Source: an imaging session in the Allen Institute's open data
# Twenty-five cells that answer for their neighbourhood in motor cortex

When a brief flash of light fires a few excitatory neurons in this patch of mouse motor cortex, almost none of the surrounding cells join in. Most become slightly quieter. But 25 of the 470 recorded neurons respond strongly, their calcium rising about 45 ms behind that of the stimulated cells, and they do so for most spots within a fifth of a millimetre. This document calls them followers. With no flashes at all, the same cells tend to rise and fall together across the whole field.

The followers behave like somatostatin interneurons, inhibitory cells that pool local excitation and return it as inhibition. No marker confirms that identity. They also pose a puzzle: a stimulated neuron's own natural bursts, even large ones, leave its followers almost unmoved.

## The circuit and the experiment

Layer 2/3 of motor cortex contains excitatory pyramidal cells and a minority of inhibitory interneurons. Other work has described two inhibitory loops between pyramidal cells. Parvalbumin basket cells respond at once and give fast inhibition. Somatostatin Martinotti cells receive synapses that strengthen during a rapid spike train, so they fire late and give delayed inhibition (Obermayer and colleagues, 2018, Nature Communications).

The mouse was a nine-month-old female in her 32nd session of a brain–computer interface task. Her glutamate-releasing neurons, selected through the Slc17a6 gene, carried the light-gated channel ChRmine and a calcium indicator. A virus supplied a second indicator, GCaMP8s, to neurons regardless of type. Inhibitory cells could therefore be seen, but should not have been directly excitable by light. The imaged plane lay 155 µm deep in primary motor cortex and spanned about 0.9 by 0.45 mm. That scale is inferred from the size of cell bodies; the recorded calibration would double every distance. Activity is given as ΔF/F, the percentage rise of a cell's fluorescence above baseline.

The session began with 21 minutes of mapping. A laser focused on a single cell delivered a 92 ms flash every 0.64 s to one of 100 sites, visiting each about 20 times. After a rest came 119 task trials, in which one chosen cell, the conditioned neuron, drove a water spout towards the mouth. The mouse had ten seconds to bring it within reach. A second rest and a second mapping followed. The image dimmed for part of the task and in the second rest, as water ran out from under the lens.

The flashes worked well. At all 96 sites with an identifiable target cell, that cell responded, by a median of about 180% ΔF/F. Light also excited roughly 60% of the other cells within 20 µm, but under 1% of ordinary cells at 30–50 µm. Each flash thus fired about two of the recorded neurons, three if fainter cells are counted, and probably others above and below the plane. All measurements below come from this one session in one mouse.

## A few cells receive nearly all the visible excitation

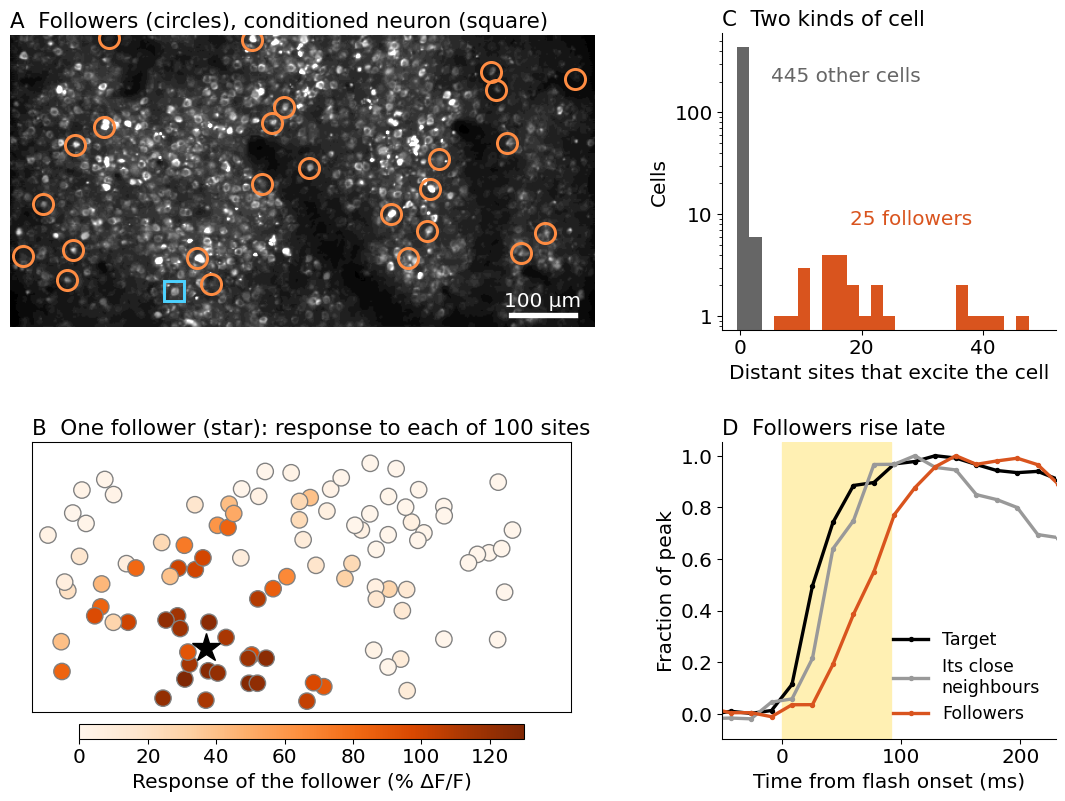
Beyond 50 µm from the flash, 557 pairings of a site and a cell showed clear excitation in both mappings. Shuffling the site labels yields about one. Of the 557, 539 belonged to the 25 followers, which lay scattered across the field (panel A). Each follower answered between 7 and 47 sites, with a median of 16. Of the other 445 cells, 435 answered no distant site and the rest answered three at most (panel C). Followers were thus 5% of these clearly recorded cells, and about 3% of the thousand or so visible when fainter ones are included.

A follower pooled its surroundings densely (panel B shows one of the strongest). On average it responded to 89% of sites 50–100 µm away, 51% of sites at 150–200 µm and 13% at 250–300 µm. For other cells between 50 and 200 µm, the figure was 0.15%. Seen from the other side, 97 of the 100 sites recruited at least one follower, and a typical site recruited five.

These responses were large, with a median of 41% ΔF/F. A follower's best site drove it detectably on about nine flashes in ten. Nor were the followers a lucky selection from noise. The first mapping alone picked out 26 cells, including all 25, and in the second mapping these cells rose by an average of 44% to sites 50–200 µm away.

Distance was not the only rule. Sites equally far from a follower could differ greatly in effect, and those differences repeated between mappings (correlation 0.83). The likely basis is heavy convergence of local axons onto the followers, with strengths that vary from one small cluster of neurons to the next. Weaker connections among pyramidal cells surely exist too, but calcium imaging misses inputs that do not change firing.

## Followers respond late, as synaptically driven cells would

Target cells reached half their peak about 25 ms after the flash began. Followers took about 71 ms (panel D above, with the flash shaded). Their signal barely moved for the first 30 ms and went on climbing after the light was off. A given follower was about equally late for sites within 100 µm and sites beyond 200 µm.

The dull explanation would be that followers are unusually sensitive to stray light. Their timing argues against it. Close neighbours of the target, weakly driven to a similar amplitude as the followers, reached half their peak in about 35 ms. And in the eight cases where a flash landed only 12–20 µm from a follower, that cell still took a median of 70 ms. The one follower lying directly under a flash did rise fast, but it was dim and its signal may have included another cell.

The delay suggests a cell that needs several spikes from its inputs before it fires, which is the known behaviour of the strengthening synapses onto somatostatin cells. Followers also looked different. They were 1.9 times as bright as their surroundings, against 1.4 for other cells, as might be expected of neurons that fire steadily or hold more indicator. Brighter followers rose more slowly (rank correlation 0.45), so slow calcium handling could contribute to the delay, and other interneuron types cannot be excluded.

## The rest of the neighbourhood is suppressed

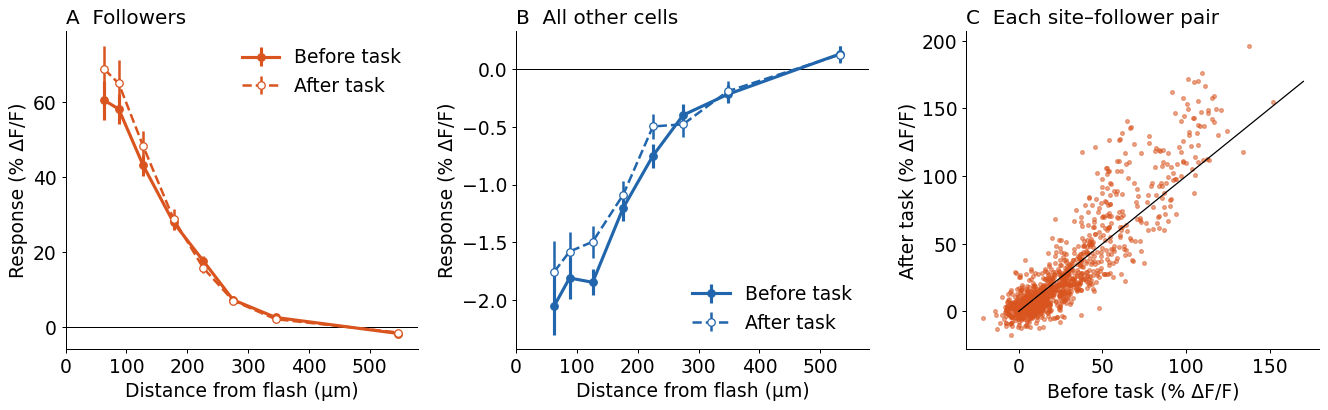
The other cells moved in the opposite direction over nearly the same territory. Between 50 and 200 µm from a flash they fell by 1.5% ΔF/F, relative to flashes far away. The effect was small but very widespread: it appeared around 98 of the 100 sites and in 86% of these cells. Follower excitation halved by about 170 µm, the suppression halved by about 200 µm, and both had largely faded by 350 µm (panels A and B).

The dip was the same size with or without correction for the glow of surrounding tissue. It was also about three times deeper in cells that had just been strongly active than in quiet ones, 3.6% against 1.2%. Inhibition should act this way, since only a firing cell has spikes to lose.

Averaged over all cells, the response at these distances was slightly positive, about 1%. That average describes almost no neuron. It mixes a few cells rising by 43% with hundreds falling by 1.5%.

A suppressive surround after stimulating single neurons is known from auditory and parietal cortex (Khoury, Ferrone and Runyan, 2025, Journal of Neuroscience). Here the followers are natural candidates for producing it, but the main evidence is their matching reach. Sites that recruited them more strongly suppressed only slightly more, if at all (rank correlation 0.1 to 0.3, depending on the measure of recruitment). The depth of a site's dip barely repeated between mappings, so a real link could be hidden. Fast basket cells, whose spikes calcium indicators report poorly, may supply part of the inhibition.

## Without flashes, the followers fluctuate together

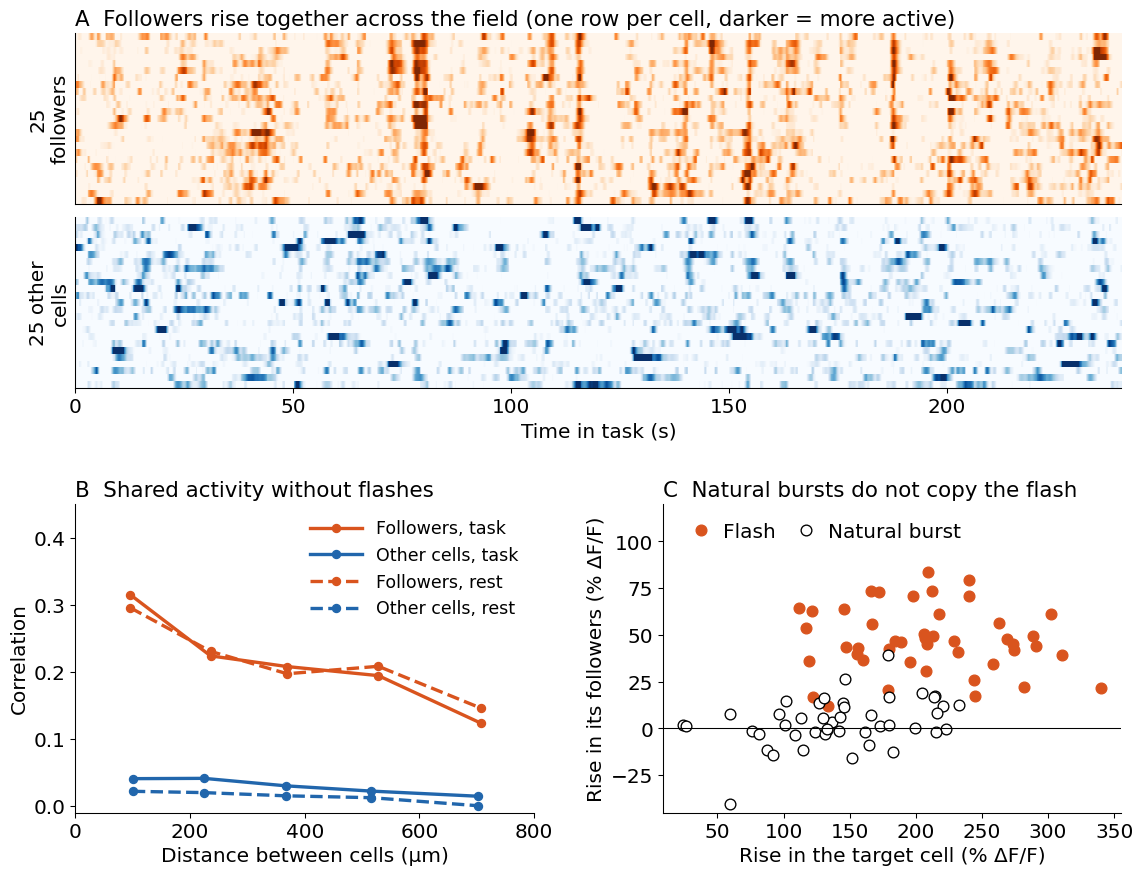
Followers were defined only by their responses to flashes, yet they also stood apart in natural activity (panels A and B). During the task, the average correlation between two followers was 0.21. For other cells with equally clear signals it was 0.03. At rest the figures were 0.21 and 0.015, so the group did not depend on rewards or trial structure. Followers correlated with ordinary cells at only 0.02.

The group extended further than any flash could reach. Followers within 200 µm of each other correlated at 0.29, and those more than 400 µm apart still correlated at 0.17. Brain movement and background glow explain little of this. With estimates of both removed, followers correlated at 0.17 overall and the comparison cells at 0.01. Six of the ten cells that answered only one to three sites also moved with the group, so the class is probably somewhat larger than 25.

Each follower therefore seems to combine a local input, a few hundred micrometres wide, with a signal shared across the field. Somatostatin cells are known to be highly coordinated as a population, as Khoury and colleagues review, which gives separate support for the proposed identity. The source of the shared signal is a guess. Acetylcholine, which excites Martinotti cells, could provide it, as could common input related to arousal or body movement. Neither pupil size nor posture was available to test this.

## A neuron's natural bursts do not do what the flash does

If one pyramidal cell could drive its followers, its own bursts should recruit them too. They barely did (panel C above). In 45 well-recorded target cells, flashes raised the target by an average of 209% and its followers by 47%. Across 878 large natural bursts, the same targets rose by 142% and the same followers by only 3.5%. Followers more than 400 µm away rose by 2.7% at those moments, so any local effect was a few percent at most. Bursts at rest did no better than bursts during the task.

The conditioned neuron gives the cleanest case, because its natural bursts matched the flash in size. A flash raised it by 189% and its followers by 46%. Its 21 largest natural rises averaged 200%, and its followers' average change was about zero.

Across sites, too, the size of the target's response did not predict how strongly followers were recruited (rank correlation 0.09). Only a faint trace of a one-to-one relation appeared. Target–follower pairs with stronger flash responses were slightly more correlated in natural activity (rank correlation 0.12).

The flash therefore delivers something that one naturally bursting neuron does not, but what that is remains a guess. One candidate is synchrony: several cells start firing at the same instant, and their inputs add up in the follower. Yet sites that fired no visible neighbour of the target raised nearby followers by 48%, much like sites that fired three or more (50%). The extra input would have to come mainly from cells outside the plane or from passing axons, perhaps including thalamic ones, since thalamic neurons express the same gene. Another candidate is firing rate. Equal calcium signals need not mean equal spike trains, and natural bursts may spread their spikes too thinly in time to strengthen the synapses. These maps are best read as the effect of an artificial volley, and they may greatly overstate the everyday influence of a single neuron.

## The conditioned neuron switched on at once, and in company

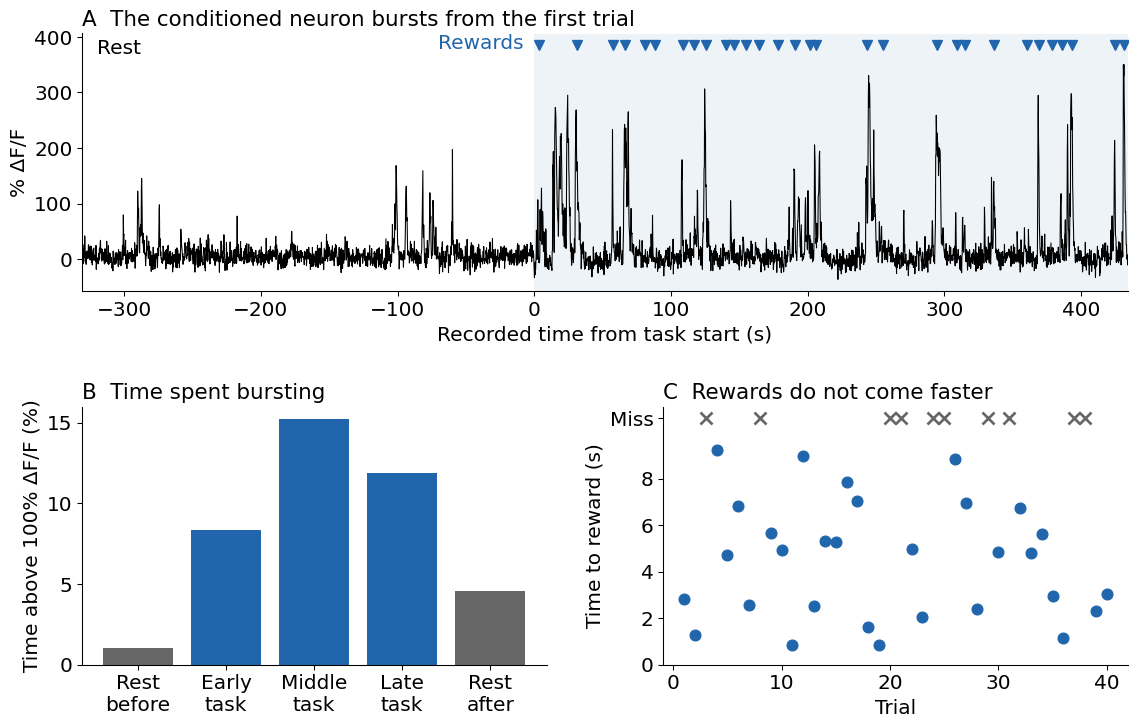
Large calcium events were rare in most cells. The median neuron produced fewer than one per minute at rest and about one per minute in the task. A typical event lasted one second, and the busiest tenth of cells produced 39% of all task events.

Against this background the conditioned neuron changed sharply. It spent 1.1% of the first rest above 100% ΔF/F, 11% of the task and about 4% of the second rest (panels A and B). Its longest burst in the first rest lasted 2.5 s. Within the first 22 s of the task it produced one lasting 8 s, and a later one ran for 21 s. From first rest to task, its event activity grew eightfold while the population's doubled, and in absolute terms its increase was among the five largest of the 470 cells.

In this task, mice typically improve over tens of trials (Daie and colleagues, 2026, bioRxiv preprint). This experienced mouse did not. She earned 8, 9, 6 and 7 rewards in the first four sets of ten trials, and 83 in all 119. Time to reward, a median of 4.8 s over the first 40 trials, did not shorten (panel C). The neuron did burst more in the middle and late task than early on, 15% and 12% of the time against 8%. But minute-to-minute swings were too large to establish a trend.

The task also put weak pressure on the cell. Reward times exist only for the first 40 trials, and were placed on the recording by matching spout steps to the neuron's signal, to within about half a second. A burst preceded 19 of those 30 rewards and occurred in none of the ten misses. The other 11 rewards came through small fluctuations that edged the spout forward. Two thirds of the neuron's activity fell between a reward and the next trial, when it could earn nothing. Part of that share arises because the next trial waits for the cell to fall quiet.

The neuron did not act alone. In the second before reward, as the spout arrived and licking often began, 125 cells, or 27%, were more active than usual, where chance would give about five. Other cells predicted 41% of the variance in its activity during held-out stretches of the task, an ordinary figure for a strongly active neuron here. Its 12 most correlated partners lay a median of 320 µm away, no nearer than the average cell, and flashing the conditioned neuron did not excite them. The probable explanation is a shared drive, perhaps tied to a practised movement or state of effort, in which this neuron already took part.

## The loop changed little over seconds or over the hour

Followers did not tire between flashes. When a flash had driven a follower just 0.64 s earlier, its next response was 98% of its usual size. Successive flashes came from different sites, so this shows recovery of the follower rather than of any one synapse. Over each 21-minute mapping, target responses fell by about a tenth, much of it in the first few minutes.

The map also survived the task, with 43 minutes between mappings. Site-to-follower responses before and after correlated at 0.90 (panel C of the second figure), and followers were on balance no stronger or weaker (median ratio 1.02). Individual followers did scale, typically by a fifth and by factors from 0.6 to 1.7. These changes tracked each cell's change in baseline brightness (rank correlation 0.61), so shifts in focus or in steady firing are likelier causes than synaptic learning. Beyond this scaling, a small site-specific change repeated weakly between independent halves of the flashes (correlation 0.14). The surround suppression weakened slightly, from 1.6% to 1.4%.

No distant site consistently excited the conditioned neuron, and its average response to distant flashes did not change detectably. Among ordinary cells, apparent changes in single connections did not repeat between halves of the flashes. Daie and colleagues did find connectivity changes with learning, using ten-cell stimulation across many daily sessions. One session with no behavioural improvement and noisy single connections does not contradict them. It does show that a neuron can become several times more active in a task while the strong local pathway around it, from excitatory cells to probable inhibitory ones, stays much as it was.

